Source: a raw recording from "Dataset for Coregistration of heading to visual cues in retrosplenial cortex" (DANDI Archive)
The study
Awake mice are head-fixed under a two-photon microscope inside an air-floated circular chamber with visual cues on its wall. A motor turns the chamber and the mouse walks with the floor, so its heading relative to the cues changed while its head stays still. The authors study how retrosplenial cortex relates the sense of heading to visual landmarks.

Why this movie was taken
It is one of many recordings, here from a session in which the wall cues were swapped between recordings (this one: stars). Male mouse SKKS088 expresses GCaMP6s in excitatory neurons (Slc17a7-Cre); cell bodies and neuropil brighten when neurons fire. One greyscale fluorescence panel, 1.45 µm per pixel. The clip is an excerpt, 0 to 53.7 s, 180 frames about 0.3 s apart, each averaging 3 raw frames, with 2x2 binning, light smoothing and fixed contrast; no motion or bleaching correction. The chamber is still from 0 to 3.8 s (heading about -96 degrees), then turns at about 20 degrees/s to the end, completing full turns at 21.6 and 39.4 s. Whether lights were on is not recorded. The picture may be rotated or mirrored.

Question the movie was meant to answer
Does the fluorescence of individual cells or of the neuropil vary with chamber movement or with the mouse's heading, and if so, how consistently across turns?

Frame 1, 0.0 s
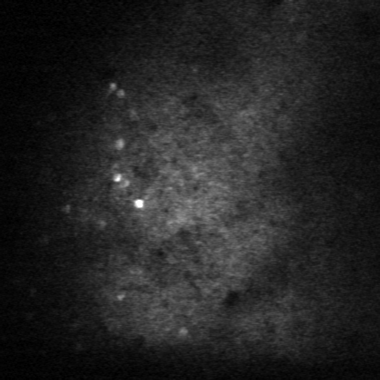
Retrosplenial cortex combines heading signals, known from other work to arrive partly from anterior thalamus, with visual landmarks and self-motion. In this preparation its excitatory neurons carry GCaMP6s, so spiking admits calcium and brightens the cell body, while dendrites, axons and synaptic activity contribute to the surrounding neuropil glow. Because the head is fixed, the coming rotation gives almost no vestibular signal, and any update of heading must come from the wall cues, if they are lit, and from walking. The indicator decays over about a second, and one turn takes roughly 18 s, so a heading-tuned cell should brighten at the same angle on each lap, whereas a movement-driven cell should follow the onset of rotation.

For now the chamber is still, at about -96 degrees. Only a few somata stand out from a diffuse neuropil haze, most in a loose row along one side of the tissue, and the brightest saturates the display. Its neighbour forms a ring, as expected when the indicator stays out of the nucleus. One frame cannot separate firing from high resting calcium or strong expression, and filled bright cells may simply overexpress. Most neurons blend into the neuropil, probably quiet or weakly labelled; the larger dark gaps are probably blood vessels.

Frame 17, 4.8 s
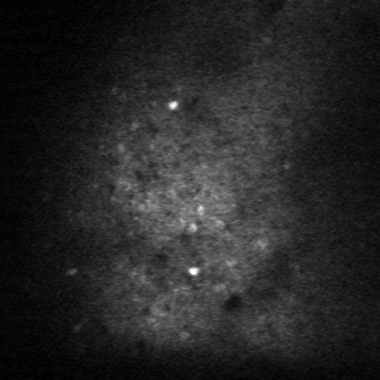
The active set of retrosplenial neurons turns over, and the change begins before the chamber moves. The row that was bright at rest loses its signal at staggered times: the ring-shaped cell and its neighbour fade by about 2.4 s, while the brightest soma dims over several seconds until it nearly merges with the neuropil. That decline fits a burst ending and calcium being cleared, so my suggestion that filled cells might simply overexpress is wrong for that one.

Two other somata emerge by 3.3 s, about half a second before rotation, and keep brightening to near saturation by 4.8 s, joined by a cluster of dimmer cells between them. Rotation therefore cannot have started their rise, though it may have strengthened it; walking, arousal or internally generated activity could have. Nor did heading change while the first group faded. The tissue shifts slightly, but opposite, staggered changes among cells argue against focus alone. Neuropil changes little overall.

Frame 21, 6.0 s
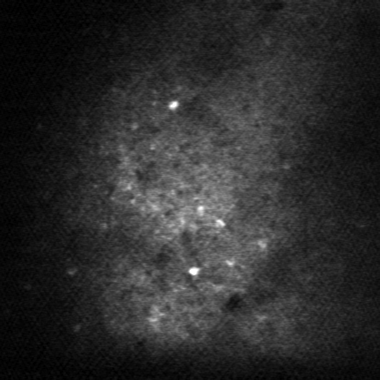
Retrosplenial activity now passes between neighbouring neurons while the chamber turns from roughly 20 to 45 degrees past its starting heading. In the central cluster, one soma that was active at 4.8 s sinks into the neuropil by about 5.4 to 5.7 s, as expected if its firing stopped and calcium was cleared. Two others close by jump between 5.4 and 5.7 s and stay bright. A rise within one frame fits a short burst of spikes. The tissue looks sharper at 5.7 s, so focus may exaggerate the jump, but the nearby cell fading argues against focus alone.

The two strongest somata stay at display saturation, probably through continued firing, though saturation hides any modulation. They span both rest and rotation, so narrow heading tuning is unlikely for them. The late risers are better candidates, but could be following walking or arousal; heading tuning predicts their return near 23.5 and 41.3 s. The neuropil brightens across the tissue by about 15 percent between 5.4 and 6.0 s, so synaptic and dendritic activity is probably rising in the wider network too, beyond the few visible somata.

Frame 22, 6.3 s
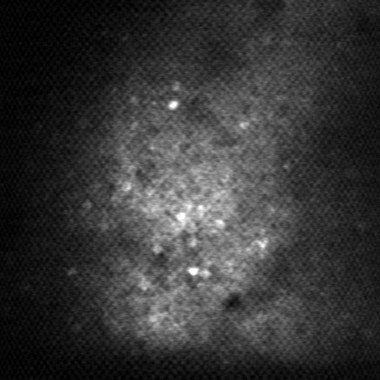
The retrosplenial network fires a synchronous burst, about 2.5 s after the chamber starts to turn. Within 0.3 s the neuropil rises by about a third, to roughly 1.5 times its resting level, across the centre and margins of the tissue alike, while several somata appear together in the central cluster, beside the lower saturated cell and farther out. Spiking can raise GCaMP6s this fast, and the neuropil rise suggests that dendrites and axons of many unseen cells took part. The image does not shift sideways in this step.

A depth movement probably adds to it. A soma that was clear to one side of the lower saturated cell almost vanishes, faster than the indicator normally decays, and the fine neuropil texture changes. A depth step could swap some cells, but would hardly brighten the whole neuropil by this much. What triggered the burst is unknown: the turn, a change of stride, arousal or internal network activity could each do it, and behaviour is not shown. At about 50 degrees past the starting heading, the new cells count as heading candidates only if they return near 24 and 42 s. The two strongest somata remain saturated.

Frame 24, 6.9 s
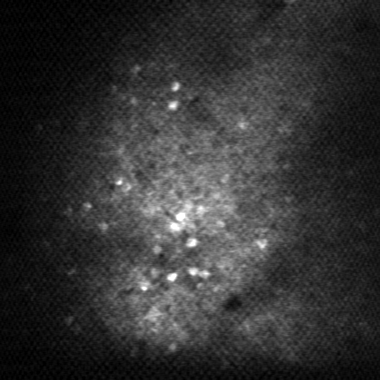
The network burst peaks and begins to subside as calcium is cleared. Neuropil is highest at 6.3 to 6.6 s and has lost about a quarter of its gain by 6.9 s. Its fine texture does not go back to the earlier pattern, so the dimming is not the tissue returning to its former depth; a small depth step may simply have persisted.

In the lower group activity changes hands. A soma about 30 µm to one side of the strong cell surges from the neuropil to near saturation by 6.6 s, as do the cell on that cell's other side and one below the central cluster, while the strong cell itself has been weakening slowly since about 5.5 s. The upper strong soma begins to fade by 6.9 s too, but its neighbour goes from faint to bright by 6.6 s. The cells that led from before rotation are thus winding down as those recruited in the burst take over.

Another soma, beside a ring-shaped cell at the tissue's flank, brightens only at 6.9 s, after the main event, which favours its own spiking. The chamber is about 60 degrees past its start, so heading tuning would predict this cell and the upper neighbour to return near 24.5 and 42.5 s.

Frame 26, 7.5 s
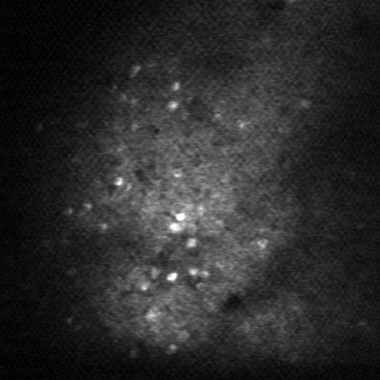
Much of the active group is falling quiet after the burst, while a few neurons hold their signal. The upper strong soma and its neighbour dim together, as do the soma below the central cluster and the pair beside the lower bright cell. The neuropil gain roughly halves between 6.9 and 7.5 s, about the pace of GCaMP6s clearance. So broad a fading therefore needs no further depth motion, although a faint disc-shaped soma vanishing within 0.3 s leaves room for some.

The two bright central somata and the flank cell that rose at 6.9 s stay bright, suggesting continued firing. The lower cell now near saturation is the one recruited at 6.6 s; the lower cell that led from before rotation is one of the fading pair beside it, so its burst did end.

A ring-shaped soma appears above the central cluster at 7.2 s and weakens slightly by 7.5 s. It may have spiked briefly or entered the plane; at about 70 degrees past the start, heading tuning predicts its return near 25 and 43 s.

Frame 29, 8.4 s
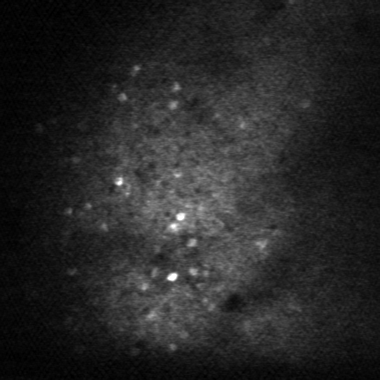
Retrosplenial activity keeps thinning to a smaller set of neurons, at a steady pace that fits calcium clearance after the burst. The upper strong soma and its neighbour, the soma below the central cluster and the pair beside the lower strong cell all fade progressively, and the ring-shaped soma seen at 7.5 s weakens too. In the central pair, the lower cell loses its near-saturated signal by 8.1 s while the adjacent one stays saturated, so firing probably fell in just one of them. The flank cell and the lower strong soma recruited at 6.6 s also hold.

Toward the flank from the upper strong pair, a barely visible soma strengthens between 7.8 and 8.4 s, a gradual rise that fits new spiking, and two faint cells emerge beside the probable vessel. With the chamber about 90 degrees past its start, heading tuning predicts their return near 26 and 44 s. The neuropil is almost back to its level before the burst, so the network event lasted about two seconds, much of that probably indicator decay.

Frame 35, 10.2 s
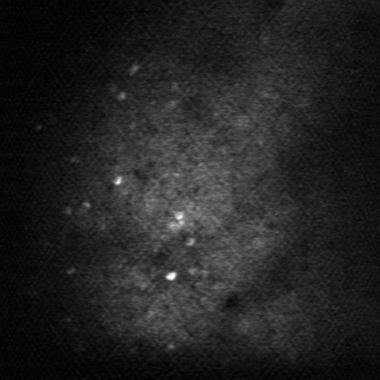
The active retrosplenial population keeps shrinking as the chamber turns from about 90 to 130 degrees past its start, probably because calcium is clearing from cells that have stopped firing. The upper strong soma and its neighbour sink nearly into the neuropil, and the small somata flanking the lower strong cell fade over one to two seconds, as does a soma on the far side of the central cluster. The two faint cells beside the probable vessel are lost by about 9.6 s, so they stay visible for only a second or so, too brief and weak to establish heading tuning.

The saturated central cell holds until about 9.6 s, then dims, consistent with a fall in its firing. By 10.2 s a compact spot separates between it and its neighbour; that abrupt change of shape suggests some residual depth motion.

The lower strong soma has stayed saturated since 6.6 s, about 75 degrees of turning. Unlike the cells that led at rest, it began only during rotation, so a broad heading preference or a slow response to movement both remain possible. The flank cell persists slightly dimmer. No strong new cell replaces those lost.

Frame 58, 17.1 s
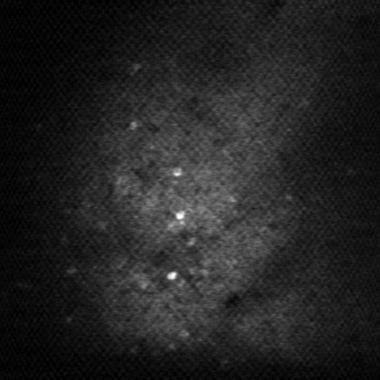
A second, smaller set of retrosplenial neurons becomes active and then largely subsides as the chamber turns from about 130 to 270 degrees past its start. The upper central soma, which had dimmed to about two thirds, returns to saturation by 12.3 s, holds through 16.8 s and weakens by 17.1 s. Its earlier decline was therefore a pause, and two bouts in one turn argue against a single narrow heading field.

A ring-shaped soma above it strengthens from 11.4 s in two pulses, with a dip near 13.5 s and a peak near 15.6 s. The cells flanking the lower strong soma peak one after the other, near 12.6 and 14.4 s, then fade, which fits separate bursts; heading tuning predicts their return near 30.5 and 32 s. The flank cell sinks into the neuropil by 17.1 s.

The tissue shifts sideways by about 5 µm at 11.7 to 12.0 s, and some of the cells appearing then may have moved into focus. Neuropil barely changes in that step, so brain motion by itself does not brighten the network as at 6.3 s. Many outlying somata fade together after 14.7 s, so depth drift may contribute there. The lower strong soma stays bright throughout, probably from sustained firing or high calcium.

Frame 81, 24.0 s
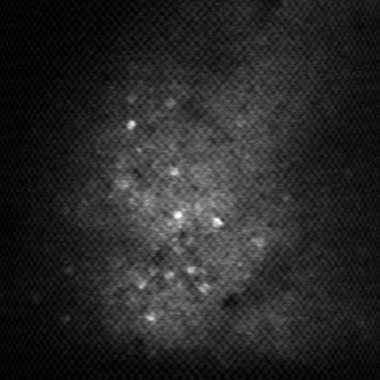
Retrosplenial activity hands over from one set of neurons to another across the end of the first turn. The lower strong soma fades from 17.1 s to a faint spot by about 21.6 s, slower than indicator decay alone, so its firing probably tapered off. At 24.0 s it has under half of its earlier signal, although it surged close to this heading a lap before, which argues against reliable heading tuning.

A soma toward the flank, about 65 µm from the earlier upper strong one and so a different cell, rises from 16.5 s, then jumps at 20.4 s and holds. Across from the central soma, a neuron brightens briefly at 17.4 to 18.6 s, reappears by 21.3 s and is strong by 23.4 s. It is one of the late risers of 5.7 s, so this return fits the heading prediction, although its earlier flicker does not. The ring-shaped cell drops out by 19.5 s and returns at 24.0 s. The central soma stays bright apart from a dip at 17.7 s.

Between 22.8 and 24.0 s several somata around the lower strong cell brighten together and the neuropil rises by about 15 percent, at roughly the heading of the 6.3 s event. That could be heading-related firing, but a shared arousal signal or another depth shift is possible, and one match cannot establish tuning.

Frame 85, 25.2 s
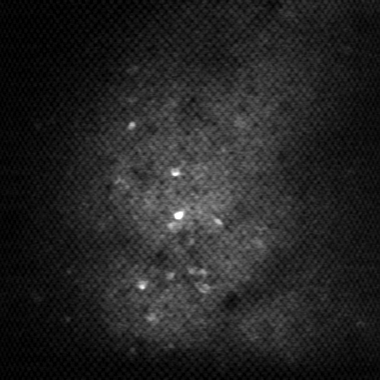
A second, weaker network event peaks at 24.3 s and fades within a second, as the chamber turns from about 50 to 70 degrees past its starting heading. Neuropil climbs to nearly a fifth above baseline, and about eleven neurons brighten while none clearly dims. The central soma saturates and stays there, and the ring-shaped cell above it brightens through 24.6 s and holds to 25.2 s, consistent with spiking. A soma just beneath the central one also emerges, while its neighbour across the cluster and the upper soma fade, as expected during calcium clearance.

In the lower group, several cells sharpen together at 24.3 s, and one turns ring-like, as the tissue shifts by about 3 µm, so motion probably adds to that step. One soma at the group's edge stays bright, but the others fade by 25.2 s as the neuropil returns to baseline.

The shared rise falls at nearly the same heading as the larger burst a lap earlier, and the ring-shaped cell's return matches the prediction from 7.2 s. Yet the ring cell's long first-lap activity argues against narrow tuning, and a movement the mouse repeats at this phase could drive both the firing and the brain motion.

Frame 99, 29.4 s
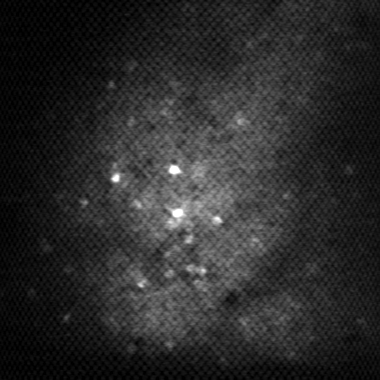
Individual retrosplenial neurons start and stop firing at different times as the chamber turns from about 70 to 155 degrees past its start. The neighbour across the central cluster, which seemed to be quieting, rebounds by 25.8 s and stays strong to about 28.5 s before weakening, consistent with new firing followed by calcium clearance. The ring-shaped cell does the reverse: it fades until about 27 s and climbs to saturation by 28.8 s. That rise comes at roughly the heading where it strengthened on the first lap, so a broad heading preference is plausible, but its activity near 70 degrees means a second bout or another drive. The central soma dips only mildly near 29.4 s, where it lost about a third of its signal a lap earlier.

At 29.1 to 29.4 s the earlier flank cell brightens abruptly, about 5 s later than heading tuning predicted. Many scattered somata brighten within the same half second, and neuropil rises by about a fifth just after the tissue shifts by about 4 µm. The neuropil gain suggests a third shared burst, perhaps with a movement of the mouse, while the few cells that dim point to some depth motion as well.

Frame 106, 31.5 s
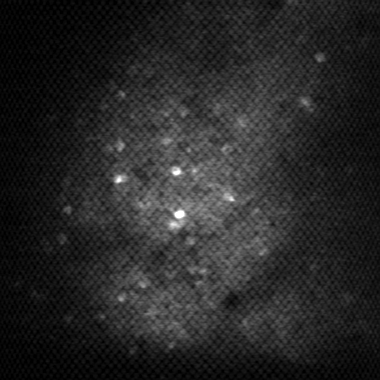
Retrosplenial activity continues to change hands as the chamber turns from about 155 to 195 degrees past its start, but part of this turnover probably comes from tissue drifting in depth. Beside the central cluster, one soma fades into the neuropil by 30.6 s while another above it emerges from 29.7 s and peaks near 30.9 s. Several outlying somata also appear between 30.0 and 30.9 s and others vanish, a spread that spiking alone need not explain.

The cell touching the central soma brightens to about 30.9 s and then weakens, which fits a short burst, since its neighbour stays saturated. The ring-shaped cell loses enough signal by 31.2 s to show a dark nucleus, probably as its firing slows. It was strengthening at this heading on the first lap, so the broad heading preference looks weaker.

The lower group gives only modest signal near 30.5 s and fades together by 31.5 s, little support for the predicted separate returns. Neuropil dims slightly too.

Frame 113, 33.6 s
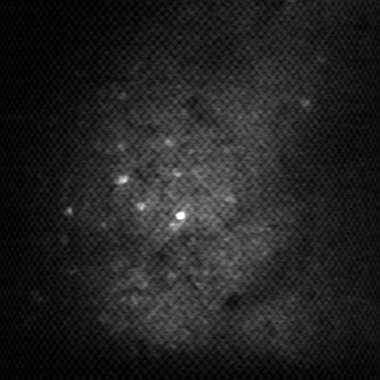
Most of the visible retrosplenial neurons fade as the chamber turns from about 195 to 240 degrees past its start. The ring-shaped cell loses its strong signal progressively until little remains by 33.6 s, as expected when spiking stops and GCaMP6s releases calcium. On the first lap it stayed active through these headings, so a reliable broad heading preference now looks unlikely. The central soma stays saturated.

At the flank, the bright signal moves about 6 µm toward the centre by 32.1 s and briefly looks elongated, so a second neuron overlapping the flank cell is probably firing as the first falls quiet.

Against the general decline, a neuron between the flank and central soma brightens sharply from 32.4 to 33.0 s and then holds with slight weakening, probably after a short burst. Its position matches the cell that was brightest at rest, so it also fires near the starting heading. Heading tuning predicts its return near 50.5 s.

The lower group and outlying somata also fade, roughly at the chamber phase of their joint loss after 14.7 s. That repeat could reflect heading-related activity, but the tissue also shifts slightly and the neuropil dims, so depth motion recurring with rotation could produce it.

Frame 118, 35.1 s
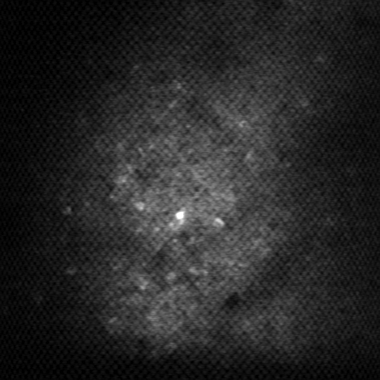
A retrosplenial neuron across from the central soma starts firing as others fall quiet, while the chamber turns from about 240 to 275 degrees past its start. It is barely visible at 33.9 s, clear by 34.5 s and still bright at 35.1 s. A rise over several frames fits accumulating spikes better than a sudden depth shift. The same cell brightened weakly and briefly at 17.4 to 18.6 s, close to this phase of the first lap; heading tuning predicts its return near 52 s. Its long activity near 23 to 29 s, however, means that any heading preference is not narrow.

The bright neuron between flank and centre, which rose by 33.0 s, loses only about a quarter of its signal by 35.1 s. So slow a fall, longer than indicator decay, suggests that it keeps firing at a lower rate. The flank cell fades more. The central soma stays saturated, now through nearly a full range of headings.

At 35.1 s several lower somata and thin linear structures sharpen together, and neuropil texture changes, so depth motion probably explains much of that step. It also shows that at least part of the lower group's recent fading could have been focus.

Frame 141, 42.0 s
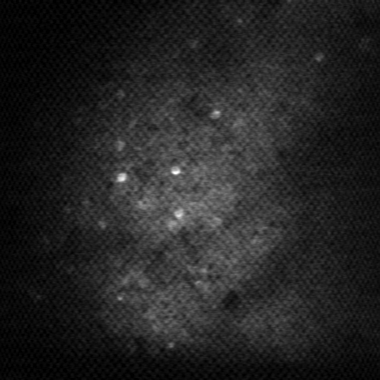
Retrosplenial activity passes to a new set of neurons as the chamber turns from about 275 degrees, through its starting heading, to about 50 degrees past it. The soma across from the central one dips at 37.5 s, peaks around 38.4 to 39.6 s and is nearly lost by 42.0 s, probably after repeated bursts. It is the late riser of 5.7 s, and it is fading rather than returning at the predicted 41.3 s. The central soma weakens to a fragmented signal by 38.4 s and recovers by 39.6 s, so its activity is not as continuous as it seemed.

The ring-shaped cell jumps to saturation between 38.4 and 39.6 s, far more than its surroundings, which favours spiking over focus. On earlier laps it was nearly silent at the starting heading, so this bout has no match. The neuropil rises by about a tenth at 39.6 s as the tissue shifts, probably a small shared event. A flank soma strengthens from 40.8 to 42.0 s, but it is centred on the neuron that took over at 32 s, not the first-lap flank cell, so it is poor support for that cell's heading prediction.

Small lower somata sharpen by 40.8 s but fade by 42.0 s, so the joint brightening seen near this heading at 24.0 s is not clearly repeated.

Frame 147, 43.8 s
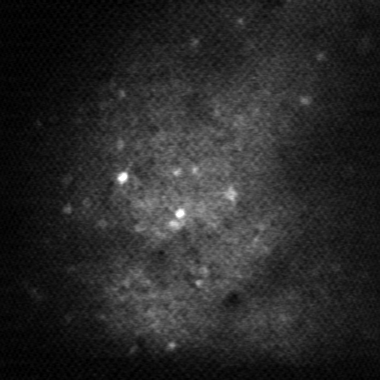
Firing in the retrosplenial population shifts back to the central soma as the chamber turns from about 50 to 90 degrees past its start. That cell goes from a dim ring to saturation between 42.6 and 43.2 s while its surroundings barely change, which favours a spike burst. It was also strong near these headings on both earlier laps, but its long activity elsewhere makes this weak evidence for tuning.

The flank soma saturates by about 42.6 s and holds, with a fine process, probably a dendrite, visible beside it. The ring-shaped cell fades steadily to 43.5 s, as expected during calcium clearance; it is falling when heading tuning predicted its return near 43 s, which contradicts that prediction.

At 43.8 s several somata appear in one step, one star-shaped, and the cell beneath the central soma brightens, while neuropil rises by about a tenth. With little sideways movement in that step and gains far outnumbering losses, a small shared burst is the likelier cause, though the loss of another soma allows some depth motion. It comes about 90 degrees past the start, where the earlier shared bursts did not fall.

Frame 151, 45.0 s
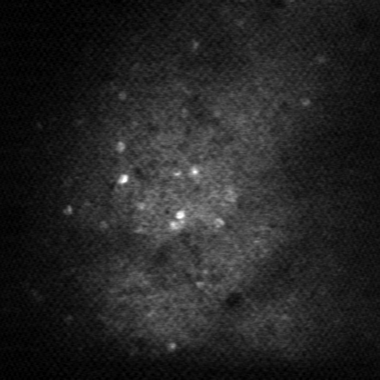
Retrosplenial neurons near the centre start and stop firing on separate schedules as the chamber turns from about 90 to 115 degrees past its start. The star-shaped soma fades gradually between 44.1 and 45.0 s, about the pace of GCaMP6s decay, as expected after a brief burst.

Of the pair above the central soma, the ring-shaped cell shrinks to a sliver while its neighbour strengthens by 44.1 s and holds. A soma beside the flank cell also gains and keeps its signal, making continued firing plausible. Across from the central soma, the earlier neighbour across the cluster emerges at 44.7 s and strengthens by 45.0 s. It was also strong near this heading on the second lap, but its activity at other headings weakens the match.

The central and flank somata stay bright. The tissue shifts and sharpens at 44.1 s, and later the lower somata and neuropil dim, partly as the shared rise of 43.8 s decays and perhaps partly from depth drift.

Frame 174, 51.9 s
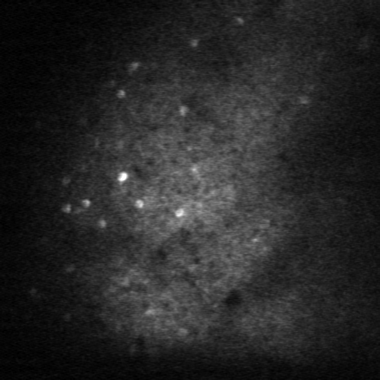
Retrosplenial activity moves from the central cluster toward the flank as the chamber turns from about 115 to 250 degrees past its start. The cell across from the central soma peaks near 46.2 to 46.5 s and fades by 50.4 s, consistent with a burst ending; it is the neuron that rose at 34.5 s, and it misses its predicted return near 52 s. The pair above the central soma fades too, and the central soma dims without disappearing.

The flank soma dips at 46.2 s, recovers, loses almost half of its signal by 48.3 s, then stays saturated from 49.5 s, with a probable dendrite visible. Its firing since about 41 s therefore waxes and wanes across over half a turn, against narrow heading tuning.

The neuron between these two is faint from 50.1 s and bright by 51.9 s, about a second later than predicted for the cell that rose by 33.0 s. This is one of the better matches, but several outlying somata brighten with it while the cell beneath the central soma vanishes, so depth motion may contribute. Those outlying cells faded near this phase on earlier laps, which weakens the idea of a recurring joint loss.

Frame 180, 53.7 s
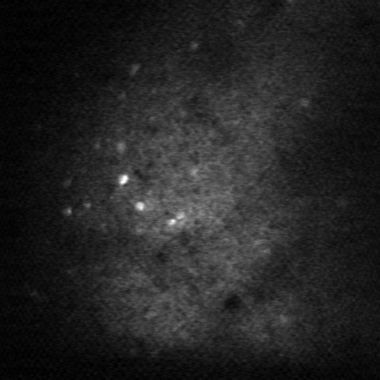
Retrosplenial neurons keep firing on separate schedules as the chamber turns from about 250 to 290 degrees past its start. The neuron between the flank and central somata strengthens further by 52.2 s, holds through 52.8 s, then loses about a third of its signal. Its peak comes roughly 40 degrees later than on the second lap, and it was silent through the first turn, so heading tuning remains unproven.

The cell beneath the central soma emerges from about 52.5 s and outshines it by 53.7 s, a gradual rise that fits new spiking. The ring-shaped cell's neighbour brightens at 52.2 to 52.5 s and fades over the next second, close to GCaMP6s decay after a brief burst; its bout at 43.8 to 46 s came at quite different headings. The flank soma stays saturated.

Several outlying somata fade together as the tissue shifts by about 4 µm and neuropil dims, so depth motion may contribute. Across the turns, no cell followed heading consistently: after sideways motion is removed, firing of the visible cells at a given heading on one turn does not predict firing there on the next beyond chance.

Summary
Excitatory retrosplenial neurons brighten when spikes admit calcium to GCaMP6s and fade as it is cleared. In other work, this cortex combines heading signals with landmarks. Here a small active set kept changing. The row bright at rest faded by about 2.4 to 5 s, while an upper and a lower neuron rose by 3.3 s, before rotation. At 6.3 to 6.6 s, about 2.5 s into rotation, the network fired a shared burst: neuropil reached about one and a half times its resting level, many somata appeared, and the signal decayed within about two seconds. Smaller shared rises of 10 to 20 percent followed at 24.3, 29.4, 39.6 and 43.8 s. The lower neuron that led before rotation gave way to another about 30 µm away, which stayed bright from 6.6 to about 17 s. The central soma joined at 6.3 s and stayed active for most of the movie, with dips near 10, 38 and 42 s. The ring-shaped cell had bouts at 11 to 18, 24 to 33 and 39 to 43 s. Two overlapping flank neurons probably alternated: one active at rest, 7 to 14 s and 29 to 32 s, the other near 32 s and from 41 s. Depth motion probably contributed, notably a lasting small step at 6.3 s and a change at 35.1 s.

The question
Individual cells vary strongly, and neuropil varies in brief shared events, but neither follows heading consistently. After sideways motion is removed, the heading profiles of 49 cells correlate on average 0.23 between turns one and two, then -0.02 and -0.11 for the other pairs; two cells pass p = 0.05, about the number expected by chance. Simulated heading cells average 0.85, though only 58 percent of them reach significance with so few turns, so weaker or rarer tuning cannot be excluded. Shared events fall near 50, 55, 160, 5 and 90 degrees past the start; the first two match, but nothing comparable occurs at that heading on the third turn. For movement, several cells rise before rotation and the large burst follows its onset, but with one onset this is not evidence of a response. Three other recordings, from this mouse and two others, show no neuropil rise of this size after onset.

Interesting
1. The 6.3 s burst recruits about 20 of 49 cells and the neuropil together, without sideways motion. A startle, a change of stride, arousal or internal network activity could cause it. Interictal-like events occur in some GCaMP6 lines, typically more than once per ten seconds (PMC5604087); one large event in 54 s does not suggest that, but cannot exclude it. I am fairly sure that it is neural, unsure of its cause. Field potential, pupil and locomotion recording over many onsets would test it.

2. The 53.7 s set partly resembles the 0.0 s set (correlation 0.58), although headings differ by about 70 degrees. Much of this is one shared neuron between flank and centre; without it the correlation is 0.35, and the bright flank cell is probably a different one. A recurring state-related ensemble is possible, as is a similar imaging depth. Confidence is low. Behavioural video and a depth reference would test it.

3. Close neighbours change hands: the central pair at 8.1 s, the lower pair at 6.6 s, the flank pair at 32 s. They may receive different inputs or inhibition. Confidence is moderate, because depth motion interferes. Volumetric imaging with a calcium-insensitive second marker, then correlation against distance, would test it.

